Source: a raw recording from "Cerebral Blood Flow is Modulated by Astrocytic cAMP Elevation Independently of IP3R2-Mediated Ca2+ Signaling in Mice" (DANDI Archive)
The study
Astrocytes wrap the brain's blood vessels. The authors ask whether raising astrocyte cAMP changes vessel diameter, and whether that needs calcium release through IP3R2. bPAC, a bacterial enzyme that makes cAMP under blue light, was expressed in mouse cortical astrocytes by AAV. Comparisons include control mice, IP3R2 knockouts, startle and whisker stimulation.

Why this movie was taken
It is one of many recordings of vessels around a light pulse, not chosen for what it shows. Male bPAC mouse, 11 weeks, ketamine-xylazine anaesthesia; somatosensory cortex from above, one-photon macroscope. The file lists an Itpr2 mutant strain, but the caption does not say whether this animal is a knockout. Albumin-mScarlet labels plasma, so vessels are bright; cAMP and calcium are not shown. Left: fluorescence. Right: smoothed change from the first 18 s, -5% (black) to +5% (white). Bright lines along both walls mean widening, dark lines narrowing, one of each movement. Blue light: 18.9 to 19.9 s; its leak can dim all vessels then. 150 frames, 0.8 s apart (four averaged), 0 to 119.2 s, excerpted from a longer recording. Small sideways shifts were corrected and broad brightness changes divided out. Scale not recorded.

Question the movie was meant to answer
Does the diameter of any surface vessel change after the blue-light pulse, and if so which vessels, in which direction, when and for how long?

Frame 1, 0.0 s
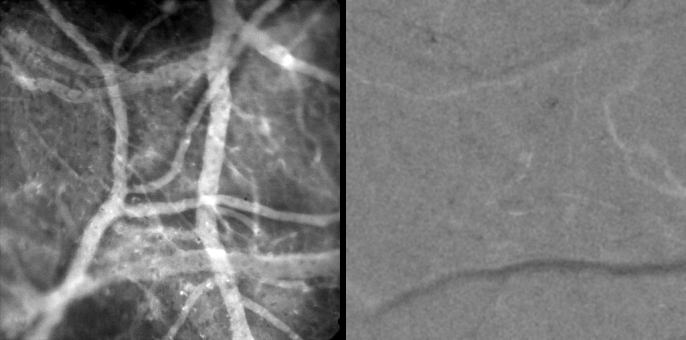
This is the surface circulation of the mouse somatosensory cortex, where pial arteries feed penetrating arterioles and veins drain the blood back. Arterial smooth muscle sets diameter: it relaxes or contracts with local neural activity, circulating signals and its own rhythm, while veins, with little muscle, change much less. Astrocytes, unseen here, wrap penetrating vessels with their endfeet and line the brain surface beneath the pial ones. The experiment will make these cells produce cAMP with bPAC and ask whether the vessels respond. IP3R2 would matter if the signal needs calcium release from astrocyte stores, but this animal's genotype is not given.

Albumin-mScarlet in the plasma outlines branching, interconnected trunks crossing broader, dimmer vessels. Arteries and veins cannot be assigned safely from shape alone.

No light has been given, so this is the resting state, and it is not perfectly still. The broad vessel crossing the lower field carries a single dark band inside its lumen, with no matching lines along its walls, so it holds less plasma signal there than its own early average; red cells displacing plasma is more likely than a smaller calibre. One margin of the broad upper vessel and a thin looping vessel beyond the central trunk are slightly brighter, probably for the opposite reason. The connected trunks show almost no wall lines and sit within half a percent of their early average diameter, the baseline any light response must exceed.

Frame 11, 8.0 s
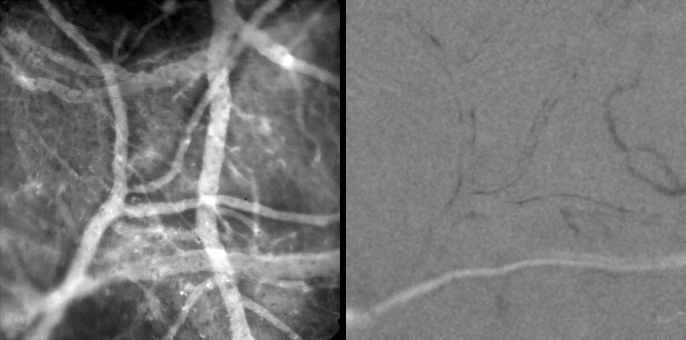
The interconnected trunks are constricting slightly before any light arrives, so this is spontaneous tone. From about 4 s, faint dark lines build along them, and by 8 s they flank parts of the long trunk and the curved branch joining it, while the cross-connecting branch shows mainly one dark edge. Their diameter has slipped from about 0.3% above to 1.3% below the early average. Paired lines mean narrowing, and this gradual, shared change across connected vessels suggests they are arteries whose smooth muscle is drifting through slow vasomotion.

The broad lower vessel behaves differently: its dark band turned bright within 1.6 s, nearly faded by 4 s and brightened again by 8 s. The band lies within the lumen rather than along both walls, so it probably reflects a changing mix of plasma and red cells in a flow lane, as in veins elsewhere, not calibre. The thin looping branch, dark by 8 s, may also be carrying less plasma.

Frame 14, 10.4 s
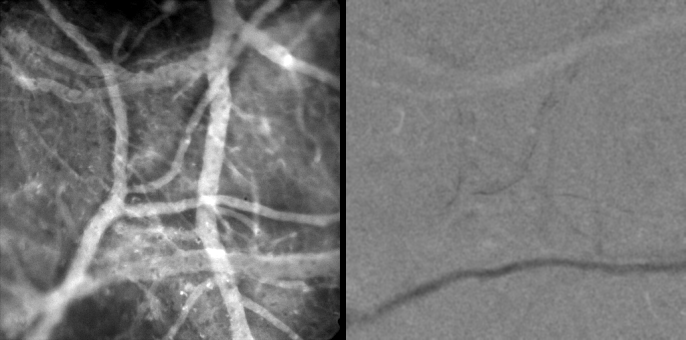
The connected trunks are relaxing back toward their early average diameter, so the spontaneous constriction was small and brief. Their dark edge lines were clearest at about 8.8 s and had largely faded by 10.4 s from the long trunk and the cross-connecting branch, while the curved branch keeps a weak trace. A rise and fall over several seconds, without light, fits slow vasomotion by arterial smooth muscle, although the lines are near the noise.

The broad lower vessel's central band flipped from bright to dark between 8.8 and 9.6 s and had deepened by 10.4 s. The looping branch went from dark through neutral to bright and back to neutral in the same interval. Vessel walls rarely reverse so fast, and neither vessel shows paired edge lines, so this supports shifting plasma and red-cell content in flow lanes. Breathing- or heartbeat-linked flow, sampled too slowly here, could contribute. The broad upper vessel now brightens faintly along its course, probably for a similar reason.

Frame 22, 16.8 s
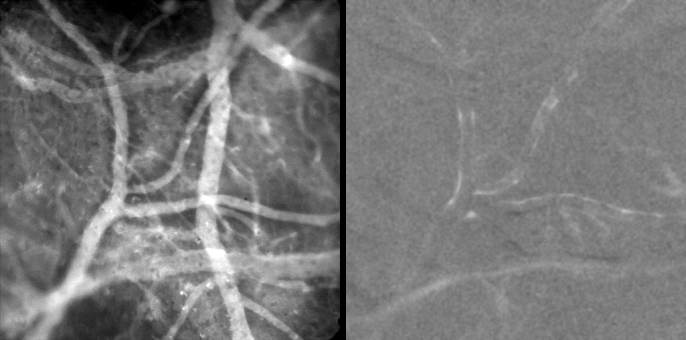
The arterial network is now dilating on its own, about two seconds before the blue light. Its walls were near their average position at 12.8 s; from 13.6 s paired bright edges appeared on the upper part of the left trunk and along stretches of the curved branch, and they strengthened through 16.8 s, when the network is about 1.7% wider than its early average. It was about 1.4% narrower at 8.8 s, so spontaneous tone alone swings diameter by roughly 3%. Gradual widening of connected vessels suggests their smooth muscle is relaxing together, probably in slow vasomotion. The cross-connecting branch brightens mainly along one wall, with patchy darkening opposite near the junction, so sideways movement may contribute there, but beyond the central trunk it widens in step with the others.

The thick central trunk shows no matching paired edges and keeps its diameter within half a percent, and the responding branches appear to continue across it, so it is probably a vein. The broad lower vessel keeps flipping between bright and dark, and the thin loop brightened only briefly around 16 s, consistent with changing plasma content.

The light will arrive on a rising baseline.

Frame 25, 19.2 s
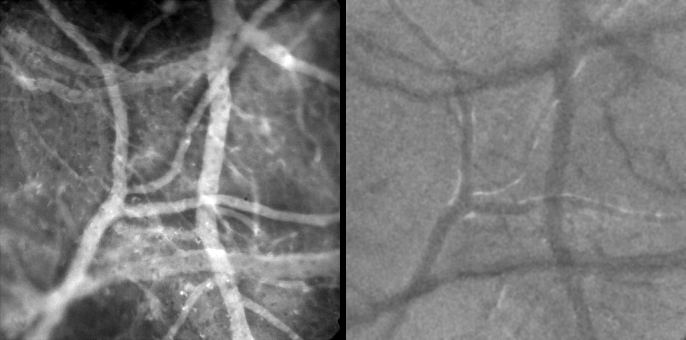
The blue light is now on, so bPAC in the astrocytes should be starting to make cAMP, but no vessel shows a calibre response yet. The spontaneous dilation that began at about 13.6 s has levelled off: the bright edges on the left trunk and curved branch stay much the same through 17.6 and 18.4 s and persist at 19.2 s. They therefore belong to the pre-light baseline, with arterial smooth muscle probably still partly relaxed. The cross-connecting branch remains mostly one-sided, so movement is still possible there.

The sudden darkening at 19.2 s fills whole lumens in arteries and veins alike, as expected from light leak reducing vessel contrast, so it is not constriction. The broad lower vessel went from bright to dark and the thin loop was already dark at 18.4 s, so their usual plasma fluctuations are mixed in.

In general, bPAC makes cAMP quickly but vessel tone takes longer to follow, so any response must be judged after the light ends.

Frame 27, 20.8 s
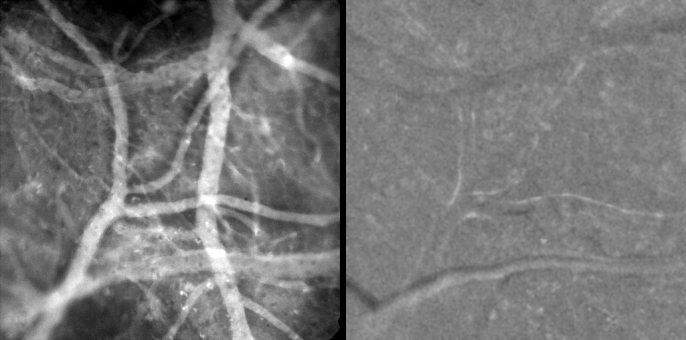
The arteries have not yet shown a response to the pulse; they are still carrying the dilation they had before it. With the blue light off, the darkening that filled every lumen lifts by 20.0 s and is essentially gone from the left and central trunks by 20.8 s, confirming light leak rather than constriction. The left trunk keeps its paired bright edges, while those on the curved branch weaken at 20.8 s, so its smooth muscle may be regaining a little tone. Faint edges continue below the junction on the left trunk, but are too weak to call new widening. The cross-connecting branch remains mainly one-sided.

The broad lower vessel now carries a bright band beside a dark one along its course. Side-by-side lanes like this probably reflect plasma-rich and cell-rich streams shifting across a vein, although slight sideways movement could contribute. The broad upper vessel stays somewhat dark, probably also from plasma content.

Astrocyte cAMP has probably risen by now, but this movie cannot show it.

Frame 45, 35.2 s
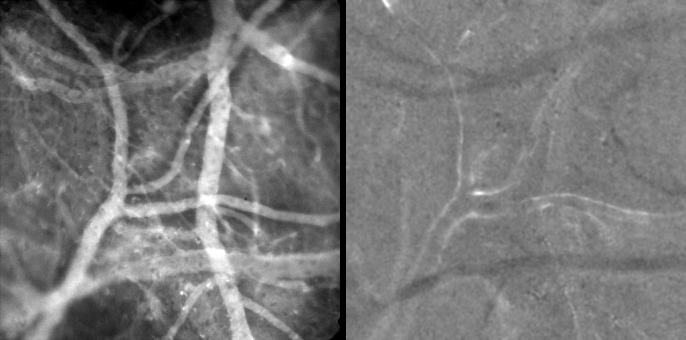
The arteries first lose their earlier dilation, then widen again, and this second widening is the first candidate response to the light. The left trunk's paired edges weaken by 23.2 s and are almost gone at 25.6 s, when the network is back at its early average, so smooth muscle had regained tone. From about 28 s, some 8 s after the pulse ended, edges reappear around the junction and strengthen through 35.2 s, when the arteries average just over 2% wider. The trunk below the junction now has clear bright lines along both walls and is about 2% wider, more than before the light, while the curved branch and the feeder only match their pre-light widening. The cross-connecting branch beyond the central trunk is about 3% wider although mainly one wall moves outward.

A delay of seconds would allow astrocyte cAMP to act through released vasodilators; in neurons, a brief flash through bPAC raises cAMP within about a second and it decays by half in some 10 s [PMC8522238]. Another vasomotion cycle remains possible, and so does the light itself: blue light dilates surface arterioles in mice without light-sensitive proteins, also under ketamine-xylazine [PMC5290324]. Size and duration will help decide. The central trunk lacks paired edges. The lower vessel keeps flipping, and one margin of it has stayed darker since about 20 s, perhaps a lane richer in red cells.

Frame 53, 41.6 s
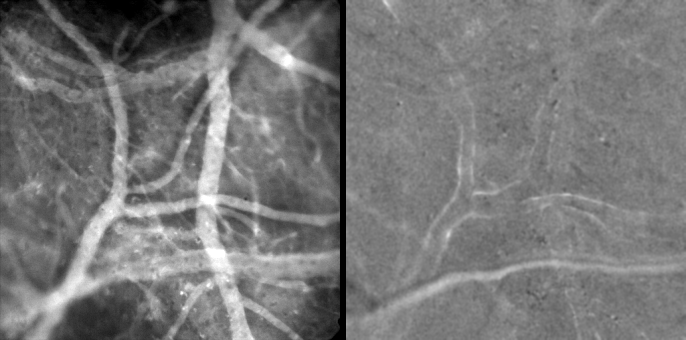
The arterial dilation is largely holding about 22 s after the light ended, although it is already just past its peak: the network averaged about 2.7% wider near 37 s and 2.2% now. The upper left trunk takes part. A faint second edge appears on its upper stretch by 37.6 s and both walls are clear at 40.8 and 41.6 s. The trunk below the junction keeps paired edges throughout and is about 3% wider, so its smooth muscle remains relaxed there. The curved branch is fading near its origin, and the cross-connecting branch has lost brightness at its far end, so smooth muscle is regaining tone in some branches before others.

This widening has lasted over 13 s, somewhat longer than the roughly 10 s pre-light episode. That would suit a sustained vasodilator signal, perhaps downstream of astrocyte cAMP, but its trough-to-peak size is no larger than the spontaneous swing before the light, so slower vasomotion is not excluded. The broad lower vessel passed from dark to side-by-side lanes, dark again, then bright, still resembling venous plasma shifts rather than a calibre change.

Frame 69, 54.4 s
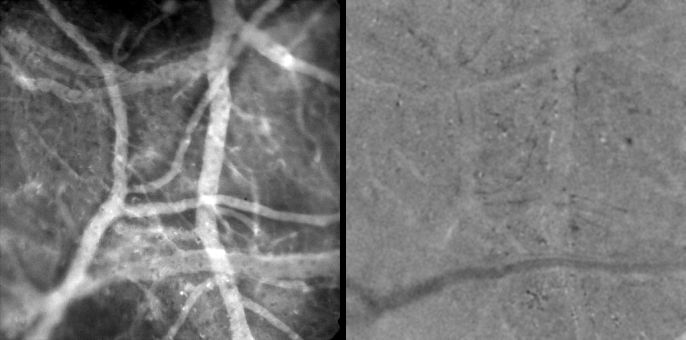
The arteries are regaining tone, and the dilation that began around 28 s is ending. Paired edges still outline the left trunk above and below the junction at 48.0 s, with the network about 1.9% wider, so its smooth muscle stayed relaxed until then. The edges weaken at 50.4 and 52.0 s and are nearly gone by 54.4 s, apart from a short trace below the junction. The cross-connecting branch and its offshoot fade on the same schedule and so shared the widening, although their edges were mostly one-sided.

The episode lasted about 25 s, over twice the pre-light one. That duration fits a transient response to the pulse, ending as the vasodilator signal declines, but one trial cannot exclude slow vasomotion.

The last step is abrupt: within about 1 s at 54.4 s the smaller branches drop to 1 to 2% below their early average, with thin dark lines along the curved and cross-connecting branches and the upper left trunk, while the trunk below the junction stays slightly wide. The fall is shared across branches and the picture stays equally sharp, so brief narrowing explains it better than movement or focus. The lower vessel keeps flipping and the loop brightens briefly around 52 to 54 s, without calibre changes.

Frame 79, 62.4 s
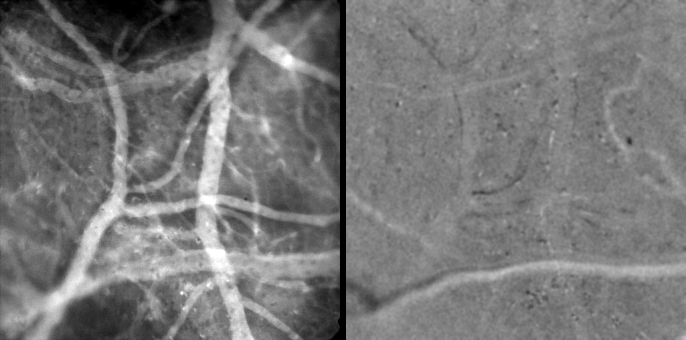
The smaller arteries are slipping slightly below their early average diameter while the left trunk below the junction is still at or just above it. After the sharp drop at 54.4 s they recovered to average by about 58 s, then narrowed again: by 62.4 s the curved branch and the feeder are about 2% narrower and the upper left trunk about 1%. A dark line along the curved branch emerges at 60.0 s and is distinct by 62.4 s; on its far part both walls darken, which fits smooth muscle regaining tone. Near the junction the line lies along one wall, and the central trunk has opposite signs on its two walls, so a slight local displacement may add to it. A post-dilation undershoot or the next vasomotion trough could explain the narrowing. The dilation has not been renewed.

The broad lower vessel goes from dark through side-by-side lanes to bright, and the loop brightens at 56.8 to 58.4 s, fades, then returns from 61.6 s. Both still look like changing plasma content.

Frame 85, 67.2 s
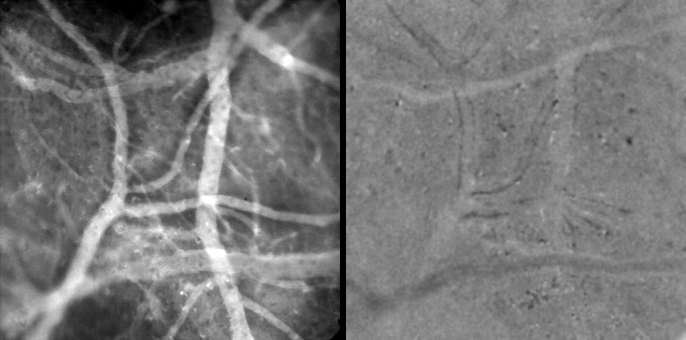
The smaller arteries deepen their narrowing, to about 3% below the early average in the curved branch and feeder and 2 to 2.5% in the upper left trunk at 66.4 s. The dark line on the curved branch weakens around 64.0 s, then returns, and by 66.4 and 67.2 s dark lines run along both sides of much of this branch, the upper left trunk and its feeder above the crossing. Edges along the cross-connecting branch and its offshoots darken too. Opposing walls darkening together, in a picture that stays equally sharp, fit smooth muscle regaining tone better than movement or focus.

The left trunk below the junction has no dark edges and keeps its average diameter, so the narrowing is not uniform; segments may differ in tone or stiffness. It could be an undershoot after the dilation or a vasomotion trough. The arteries are now narrower than at the start of the recording, and about as far below their average as they were at most near 9 s or slightly further.

The central trunk brightens faintly across its lumen without wall lines; slow background bleaching could give this as easily as a change in plasma content. The lower vessel turns from bright to dark and the loop peaks near 64.0 s, then fades, as before.

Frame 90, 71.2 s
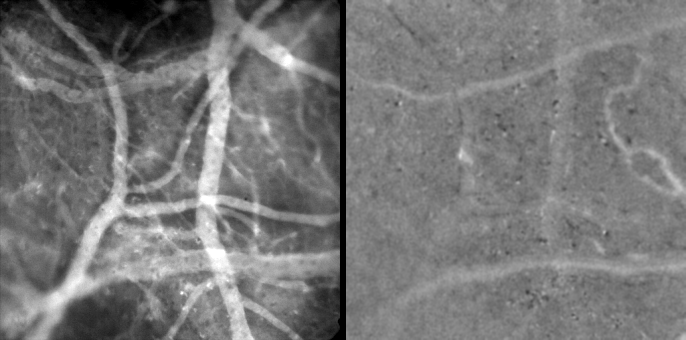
The small arteries are returning toward their early average diameter, so the deepest narrowing was brief. Dark edges on the curved and cross-connecting branches weaken at 68.0 s and are mostly gone by 69.6 s, and the outer cross-connecting branch regains its average diameter by 70 to 71 s. Recovery is incomplete elsewhere: the curved branch stays about 1.5% narrow and the feeder above the crossing nearly 2%, keeping its dark line. Fading over about 3 s fits a shallow vasomotion trough superimposed on slightly raised tone. No paired bright edges replace the dark ones, so the arteries have not dilated again. A short bright patch on the upper left trunk from 68.8 s is too local to count as widening and may be plasma filling a fine vessel that crosses it.

The thin loop brightens along its whole visible length between 68.0 and 68.8 s and stays bright, probably as more plasma and fewer red cells pass through it. The lower vessel goes from dark through side-by-side lanes to bright, and the upper broad vessel's central band strengthens, again without wall lines. These look like venous flow changes, not tone.

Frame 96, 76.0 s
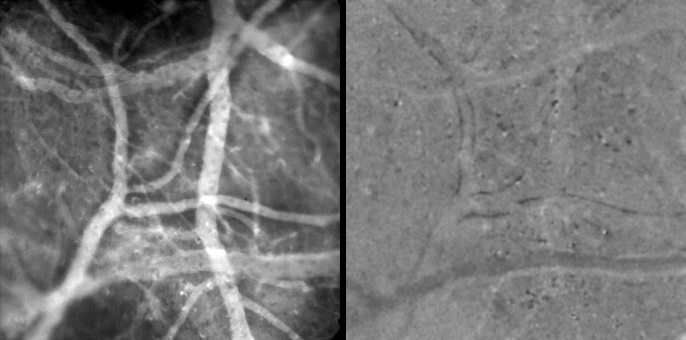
The small arteries are narrowing again, so the dip at about 67 s was not a single undershoot. Dark edges return along the feeder, upper left trunk and cross-connecting branch at 72.8 s, join the curved branch by 74.4 s and persist at 76.0 s, when the upper left trunk has clear lines along both walls. The network averages about 2% below its early diameter, with the curved branch near 3%. The cross-connecting branch darkens along both walls near the junction at 74.4 s and mainly along its upper wall farther out, yet it narrows in step with the others. The left trunk below the junction shows only faint edges and is narrower by about 1%, so it joins weakly.

Two troughs about 8 s apart suggest smooth muscle cycling through vasomotion, though two are too few to fix a rhythm. Repeated shallow dips make a lasting light-evoked constriction less likely, and the roughly 25 s dilation outlasts these swings.

The lower vessel's bright band peaks around 73.6 to 74.4 s, then gives way to a dark centre with bright margins at 76.0 s, while the loop fades: probably shifting plasma, not venous calibre.

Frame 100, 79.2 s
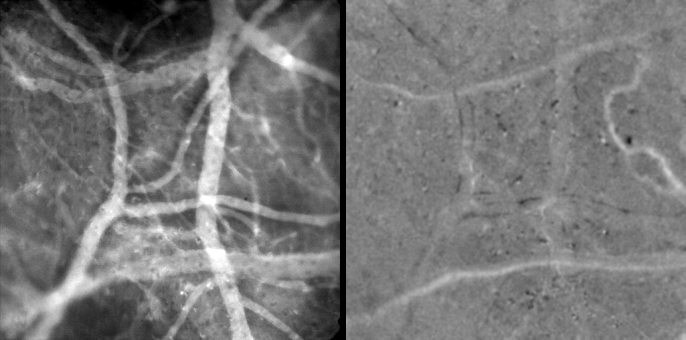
The small arteries are still slightly narrowed about a minute after the pulse, and are only beginning to relax, from about 2% below their early average at 76 s to 1.4% below at 79.2 s. Dark edges persist on both walls of the upper left trunk and on the feeder through 78.4 s and are fainter by 79.2 s. On the curved branch they shrink to short pieces, and the outer cross-connecting branch also fades. The left trunk below the junction remains about 1% narrow. This dip has lasted over 6 s, longer than the one near 67 s, so slow, irregular vasomotion fits better than a fixed rhythm.

A small forked vessel crossing the lower part of the upper left trunk brightens from 77.6 s, probably with plasma, and its signal should not be read as the trunk's own wall.

The loop fills with signal along its whole length between 77.6 and 78.4 s and brightens further, while the lower vessel goes from dark through nearly neutral to a bright central band by 79.2 s. The upper broad vessel's band also strengthens. Such fast changes without paired wall lines still suggest plasma replacing red cells in flow lanes, not dilation.

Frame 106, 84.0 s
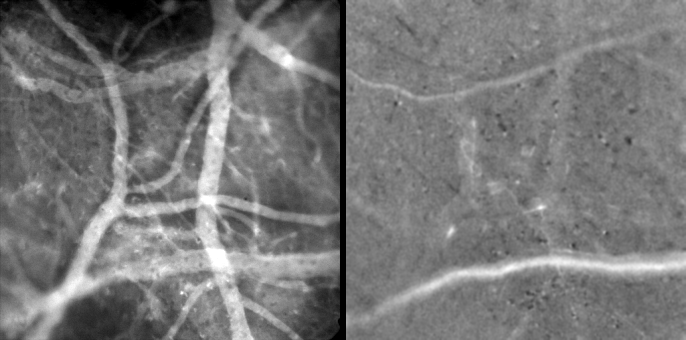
The small arteries relax quickly and now widen slightly past their early average. Narrowing holds through 80.8 s, when dark edges still line both walls of the upper left trunk and lie on the curved and cross-connecting branches, at about 1.5% below average. Within the next 3 s the upper left trunk, the trunk below the junction, the curved branch and the outer cross-connecting branch widen together by 2 to 4%, to about 1 to 2% above average at 84.0 s; the feeder only recovers to about 1% below. Such a shared change while the central trunk keeps its diameter is smooth muscle relaxing across the network, a spontaneous swing nearly the size of the pre-light one. Its edge lines are faint and patchy.

Fine vessels light up at the same time: a forked one over the upper left trunk and a thin diagonal one running from there toward the central trunk fill from about 81.6 s, with bright spots below the junction and beside the central trunk. More plasma probably enters these small vessels as flow shifts.

The loop loses its excess signal between 80.0 and 80.8 s. The lower vessel's centre darkens by 81.6 s, then brightens strongly by 84.0 s without matching wall lines, again suggesting shifting plasma and red cells.

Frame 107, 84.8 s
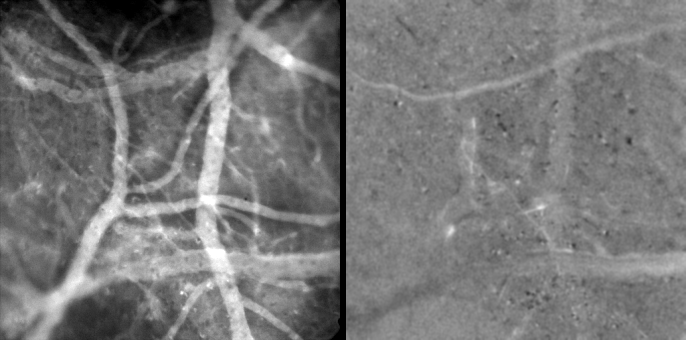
The arteries remain slightly relaxed about 65 s after the pulse. The upper left trunk, the trunk below the junction, the curved branch and the outer cross-connecting branch are still about 1 to 2% wider than their early average, much as 0.8 s ago, so this is a brief shared easing of smooth-muscle tone rather than a local change. Its edge lines are weak, and the upper left trunk's patchy bright edge is reinforced by a fine plasma-filled vessel crossing it. The bright spots below the junction and at the central crossing have not moved or spread along the walls, so by themselves they do not report widening. The relaxation is smaller than the one at 28 to 53 s, and starting so late it is probably vasomotion rather than an effect of the pulse.

The lower vessel changes much more: its strong central band collapses within 0.8 s, leaving a slightly dark stretch on one side of the field and faint parallel lanes on the other. Losing the signal so fast, without its walls moving inward, again suggests red cells replacing plasma in the imaged flow lane. The central trunk looks faintly brighter across its lumen, from plasma content or slow background bleaching.

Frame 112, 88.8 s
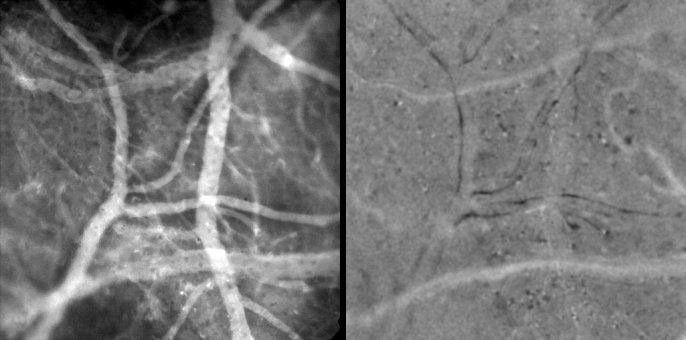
The small arteries are narrowing for a third time since the dilation, about 68 s after the light ended. The brief relaxation at 83 to 85 s is gone by 86.4 s, and in the next 2.4 s the network falls to about 2.4% below its early average, the curved branch and the outer cross-connecting branch to about 3%. Faint dark edges appear around the junction at 86.4 s, spread along the connected branches by 87.2 s and are distinct at 88.0 and 88.8 s. The cross-connecting branch near the junction and the far part of the curved branch darken along both walls, so smooth muscle is probably regaining tone. The upper left trunk darkens on one wall while the other stays pale, so slight movement may shape the lines there, but its diameter falls with the rest. The left trunk below the junction narrows by less than 1%.

A relaxation and a contraction of this size, about 3% within 5 s and far from any light, show how strongly spontaneous tone swings here. Repeated, unevenly spaced dips favour irregular vasomotion over a sustained light effect.

The loop fills with signal at 87.2 to 88.0 s, and the lower vessel's centre turns from dark to bright, again suggesting plasma shifts.

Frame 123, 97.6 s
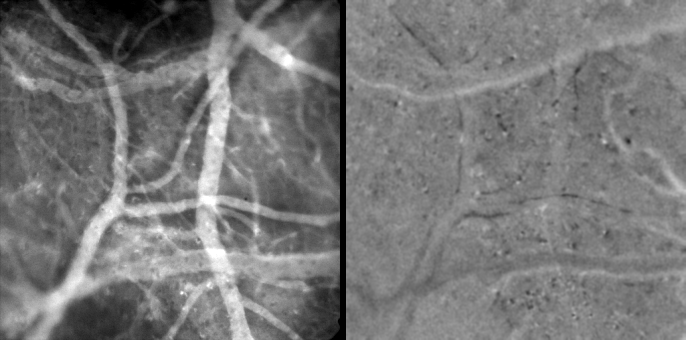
The third narrowing of the small arteries is easing only partly after about 10 s. The network stays about 2.5 to 2.8% below its early average from 89.6 to 94.4 s and is still about 1.7% below at 97.6 s, so smooth muscle has relaxed a little and kept much of its tone. Dark edges on the upper left trunk, curved branch and cross-connecting branch hold through about 94.4 s, weaken at 96.0 s and are fainter or broken by 97.6 s; the curved branch recovers most and the feeder's line lasts longest. The outer cross-connecting branch darkens almost only along its upper wall, yet it narrows in step with the others. No paired bright edges follow, so no new dilation has begun about 78 s after the light.

The left trunk below the junction now joins in: soft dark streaks lie along both its walls and its diameter is down by about 1.5 to 2%, its first clear narrowing in this recording.

The loop brightens strongly to 92.0 s, loses its signal within 0.8 s and refills by 96.0 s. The lower vessel swings from bright to dark and back, ending with a dark centre beside a bright margin. Neither change fits wall movement; red cells and plasma are probably exchanging in these flow lanes.

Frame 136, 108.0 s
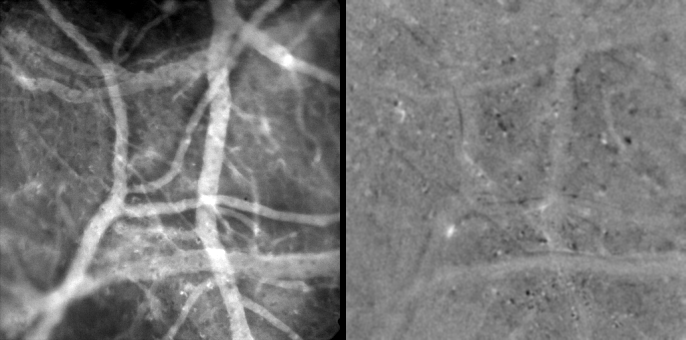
The small arteries deepen and then release their third narrowing. After the partial easing at 97.6 s they return to about 2.4% below their early average at 100.0 s, with dark edges strengthening on the feeder, upper left trunk and cross-connecting branch through 100.8 s; the lines weaken from 102.4 s and are mostly faint by 108.0 s, when the network is within about half a percent of average. The trunk below the junction takes part: dark lines along both sides sharpen by 99.2 to 100.8 s, when it is about 2% narrow, and it regains its average diameter by 108 s. Its smooth muscle was therefore probably contracting too, later than in the smaller branches.

This dip lasted about 16 s, so spontaneous tone can drift nearly as long as the 25 s dilation did. Duration alone is weak evidence for a light response.

A bright spot below the junction returns at 106.4 s, as it did during the relaxation near 84 s; it is too local to call widening, but may mark a small branch whose filling changes as the trunk relaxes.

The central trunk brightens across its lumen, by plasma content or slow background bleaching, and the lower vessel and loop keep fluctuating, consistent with plasma shifts.

